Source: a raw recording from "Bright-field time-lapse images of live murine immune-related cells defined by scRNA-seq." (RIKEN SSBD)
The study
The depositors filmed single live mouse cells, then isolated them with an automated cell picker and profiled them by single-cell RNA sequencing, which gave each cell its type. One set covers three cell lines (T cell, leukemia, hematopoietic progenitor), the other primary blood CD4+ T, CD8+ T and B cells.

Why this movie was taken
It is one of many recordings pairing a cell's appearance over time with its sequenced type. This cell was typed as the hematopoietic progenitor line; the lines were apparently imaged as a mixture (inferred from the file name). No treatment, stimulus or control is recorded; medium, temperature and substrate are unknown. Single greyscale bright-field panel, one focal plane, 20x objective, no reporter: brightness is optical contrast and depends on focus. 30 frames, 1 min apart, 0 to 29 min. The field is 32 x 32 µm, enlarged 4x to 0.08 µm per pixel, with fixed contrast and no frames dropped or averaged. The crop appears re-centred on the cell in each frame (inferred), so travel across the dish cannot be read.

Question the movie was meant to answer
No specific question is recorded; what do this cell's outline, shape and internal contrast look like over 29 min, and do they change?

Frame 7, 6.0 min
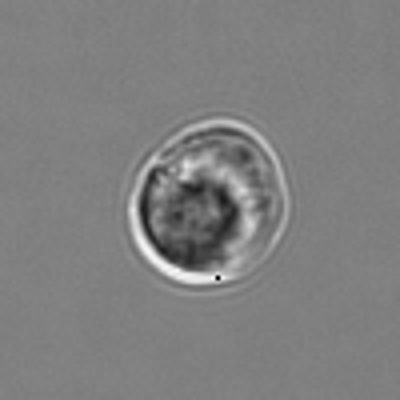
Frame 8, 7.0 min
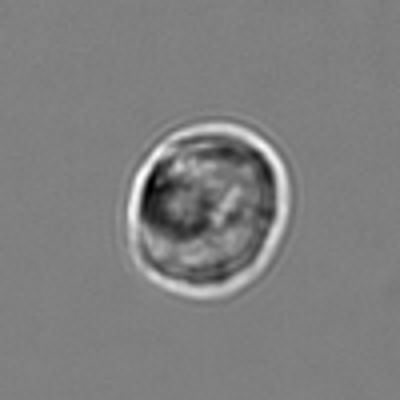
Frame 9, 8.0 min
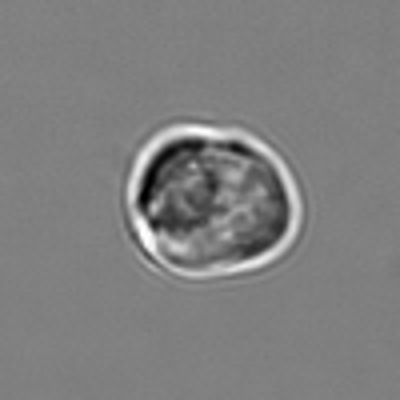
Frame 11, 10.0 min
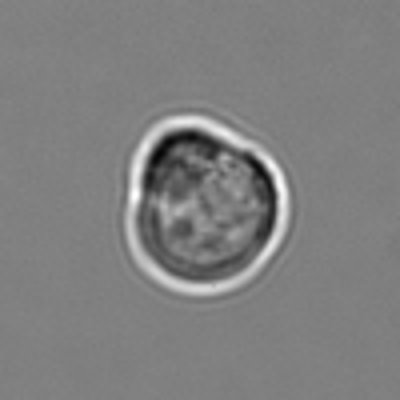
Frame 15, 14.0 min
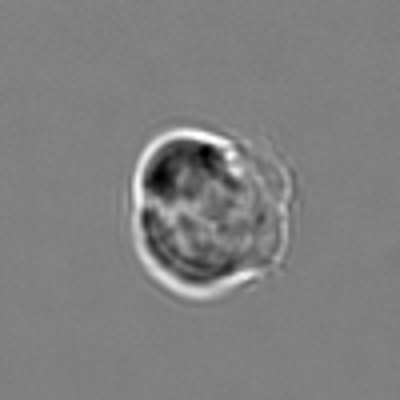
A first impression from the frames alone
The dark cap may be the bulky lobe seen end-on, making the quiet compact period partly a viewing angle. The frames show a roundish dark region with a paler core at 7-8 min and again at 12 and 14-16 min, after a larger dark disc at 6 min. Its width, about 5-8 µm, overlaps the 6-10 µm lobes seen in profile at 2-3 and 20-25 min. The cell looks compact mainly while this region is present, with strongly lobed outlines before (0-5 min) and after (19-29 min). At 19-20 min the cap region becomes the large lobe, and the dark patch is no longer distinct. A blurred outer rim beyond the cap at 13 and 17 min suggests material outside the focal plane. The inference is that one lobe or uropod-like knob persists, tipped along the optical axis for about 12 min. Alternatives are a crowded organelle cluster, a large vesicle or the nucleus. The notes treat the cap mainly as organelles and do not propose a lobe in depth.

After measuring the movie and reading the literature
Dark cap on a rounder cell; cause unresolved
For about 13 minutes one blood-progenitor cell looks smaller and carries a dark patch on one side near where a bulge later appears; a single-plane movie cannot tell a dense region inside the cell from part of the cell tilted out of view, but a bulky knob seen end-on the whole time is the less likely reading.

The first reader suggested that a dark, pale-cored cap on a progenitor cell during its rounder phase is a bulky lobe seen end-on. The deciding test, a z-stack with dyes, does not exist, so cause remains untested.

What is seen, in one cell and one episode: between 6 and 18 min a dark off-centre region holds a steady bearing and exceeds half the halo brightness in 11 of 13 frames, against 1 of 11 later and 2 of 6 earlier. The cell also covers about 13% less area, with apparent volume down about 15%, then recovers, and the main body does not swell. The area change passes a circular-shift test only at its floor (p=0.033), and the cap does not (p=0.10). Cap strength and area are unrelated within either phase, which weakens the idea that one object causes both.

Does tilt explain the cap? In simulated bright-field images a knob tipped out of plane does produce a dark cap, so the idea is physically sound. A bulky knob, of the size the reader proposed, also widens the halo on its side: none of 24 and none of 18 simulated images matched the cap strength, off-centre position and near-symmetric halo together. The real halo is near-symmetric in 11 of 13 frames; it is wide at 17 min and at 6 min, the latter confounded by a thin lamella. Small knobs, under 4 µm wide, matched in 2 of 48 images and remain possible. Dense internal regions matched in 2 of 14, needing a strong index contrast below mid-plane, so the simulations lean towards an internal region without proving it. The halo measure itself is modest: it flags 8 of 17 lobed frames.

In other movies, 3 of 3 further progenitor cells lack such a cap. One leukemia cell has one, containing granules, in both bulged and round outlines and with no link to area. A cap alone is thus no proof of tilt.

Artefact check: 4x bicubic enlargement, fixed contrast and re-centring cannot create a cap steady over 13 frames or a reversible area change. No frames were averaged and none repeat. Single-plane projection is the real limit: it could make an elongated cell look compact, and defocus sets what looks dark. Focus drift alone changes outline area too little, in the wrong direction.

Nearest opened work, PMC7010256, already shows that round leukocytes can be polarised. What is left is a description of one cell and a caution: roundness in a single plane need not mean loss of polarity.

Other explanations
1. A knob tipped along the optical axis for most of 6-18 min (first reader): 0.22, mostly as a smaller bulge than proposed. For: tipped knobs do make dark caps of the observed strength in simulation; area shortfall; approximate cap-to-lobe bearing; blurred rim at 13 and 17 min; wide cap-side halo in 2 of 13 frames. Against: 0 of 24 and 0 of 18 bulky-knob simulations match; cap strength does not track area within the phase; at 22 min the lobe nearly vanishes from profile for one frame without a strong cap (0.44).
2. Whole-cell axial elongation or less flattening, cap incidental: 0.15 as the sole account, and a likely contributor. For: area falls and returns, halo narrows with it (rho 0.90). Focus alone is unlikely: in simulation doubling halo width changes outline area by about 3%, in the opposite direction.
3. Nucleus: 0.06. No stain; not excluded.
4. Low-index vesicle: 0.04. Simulated cap too weak (0.17-0.34).
5. Focus, noise or processing artefact: 0.03.

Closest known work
Nearest: PMC7010256 (opened as passages). CLL cells, compared with HSPCs, occur as spherical with diffuse markers, spherical with polarised markers, or polarised with a uropod; spherical cells are scored non-polarised in time-lapse. Same: a round outline can hide polarity. Differs: fluorescent markers in imaging flow; no tilt, no dark cap.
PMC2794375 (opened as passages): T lymphoblasts, monocytes and HSC/HPC polarise with uropods; microtubules/MTOC at the uropod base in T lymphoblasts. Makes a structured pole plausible; stained cells, no bright-field cap.
PMC9090490 (opened as passages): 3D T cell shape over time; the uropod can vanish. T cells in collagen, fluorescent.
PMC3928359 (not opened, abstract only): bright-field imaging of phase objects; the same optical principle.
Left as new: only a description of one cell's dark cap with a reversible drop in projected area; no new mechanism is shown.

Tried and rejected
Integrated darkness as a mass proxy: rejected, bright-field intensity is not dry mass. Cap bearing against protrusion bearing in all frames (median difference 45°): unreliable, thin lamellae count as protrusions. First zero-crossing mask crashed, replaced by radial contours, which cut in at thin lamellae at 6, 14 and 18 min; without those frames compact area is still 103 µm², and the halo-inclusive mask gives a 17-18% volume drop. NaN or negative halo ratios in other movies were not used. An earlier draft claimed every off-axis tipped knob widens the halo at least 1.16-fold; the added simulations with smaller knobs disproved that, and the claim is now limited to bulky knobs.

